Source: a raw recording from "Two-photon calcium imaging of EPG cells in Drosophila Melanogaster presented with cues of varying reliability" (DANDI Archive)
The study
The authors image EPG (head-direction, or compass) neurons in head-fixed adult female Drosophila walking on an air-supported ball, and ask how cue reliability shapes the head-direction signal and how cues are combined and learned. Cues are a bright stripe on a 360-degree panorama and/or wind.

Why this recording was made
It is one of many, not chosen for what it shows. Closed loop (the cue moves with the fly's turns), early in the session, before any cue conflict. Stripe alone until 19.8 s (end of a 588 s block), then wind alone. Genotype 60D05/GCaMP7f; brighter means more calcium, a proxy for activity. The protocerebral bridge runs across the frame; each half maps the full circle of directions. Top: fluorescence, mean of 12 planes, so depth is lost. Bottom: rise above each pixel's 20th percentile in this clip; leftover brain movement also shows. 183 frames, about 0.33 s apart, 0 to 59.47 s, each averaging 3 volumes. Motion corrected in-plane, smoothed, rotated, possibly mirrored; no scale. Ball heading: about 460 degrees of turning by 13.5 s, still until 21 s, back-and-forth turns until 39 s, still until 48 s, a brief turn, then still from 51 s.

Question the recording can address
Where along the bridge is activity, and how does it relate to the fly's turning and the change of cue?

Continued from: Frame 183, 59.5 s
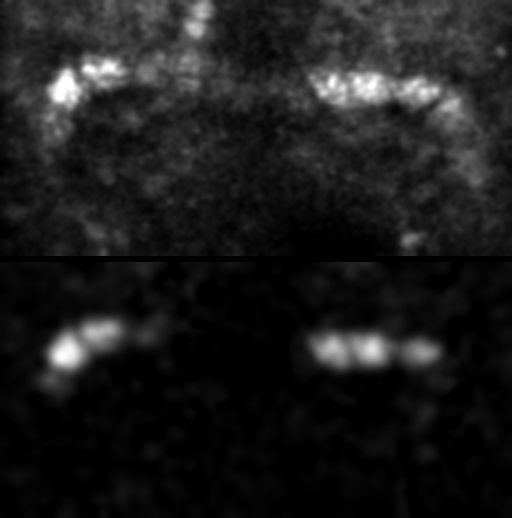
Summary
EPG neurons hold heading as one ring bump, read out once in each half of the bridge. Local excitation and broad inhibition probably sustain it, while turning input through PEN neurons shifts it. From 0 to 13.7 s, under the stripe, the bump went nearly one and a half times around its map, losing its single position from 3.6 to 5.2 s, then settled as the ball stopped. At rest it weakened but moved only about 10 to 15° until the stripe went off at 19.8 s, then slipped by about one glomerulus within roughly a second. Under wind alone it strengthened as turning resumed (22.2 s) and reversed with the ball by 25.8 s. Between 30 and 36 s it kept moving in reverse although the ball turned back. It swung out and back by 38.6 s, faded at rest, revived and moved about two glomeruli from 47.4 to 51.0 s, and faded again. By 59.1 s it had brightened and shifted once more, after the last heading reading.

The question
Largely answered for position and turning, not for wind. Activity forms matched bumps in both halves, about two glomeruli wide when sharp (0, 13.7, 26.5 s). Under the stripe, bump travel of about 520° compares with the ball's 460°, but not step by step: the bump led by about 130° at 5.6 s and then fell back. Under wind, it followed the ball from 22.5 to 30 s (about 145° and 105° in reverse), then moved about 150° in reverse from 30 to 36 s while the ball turned 55° the other way. From 36 to 58.5 s the net changes agreed again (about 110° and 130°). The bump thus stays mobile and turn-driven without the stripe, but its offset from heading slipped by about 200°. Whether wind anchors it at the new offset remains unanswered.

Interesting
1. The 30 to 36 s slip under wind is clear; its cause is not. Wind could be pulling the bump to its own preferred offset, or the bump could be drifting without its visual anchor. In three other flies given the same switch, bump and ball also parted under wind, but one also slipped under the stripe. Longer wind-only blocks, rotating the wind at rest and silencing wind-sensitive ring neurons would separate these.

2. From 3.6 to 5.2 s, with the stripe on and turning slow, nearly all glomeruli were weakly active and the bump re-formed far ahead of the ball. Two competing positions are a possible cause. The collapse is clear, the path through it is not. Faster volumes, with imaging of Delta7 inhibitory neurons, would test this.

3. The bump slipped right after the stripe went off, with the ball still and the bump weak. This fits release from a visual anchor, but it is one event, and a fly at rest through the same switch showed no clear jump. Repeated stripe offsets at rest, with and without wind, would test this.

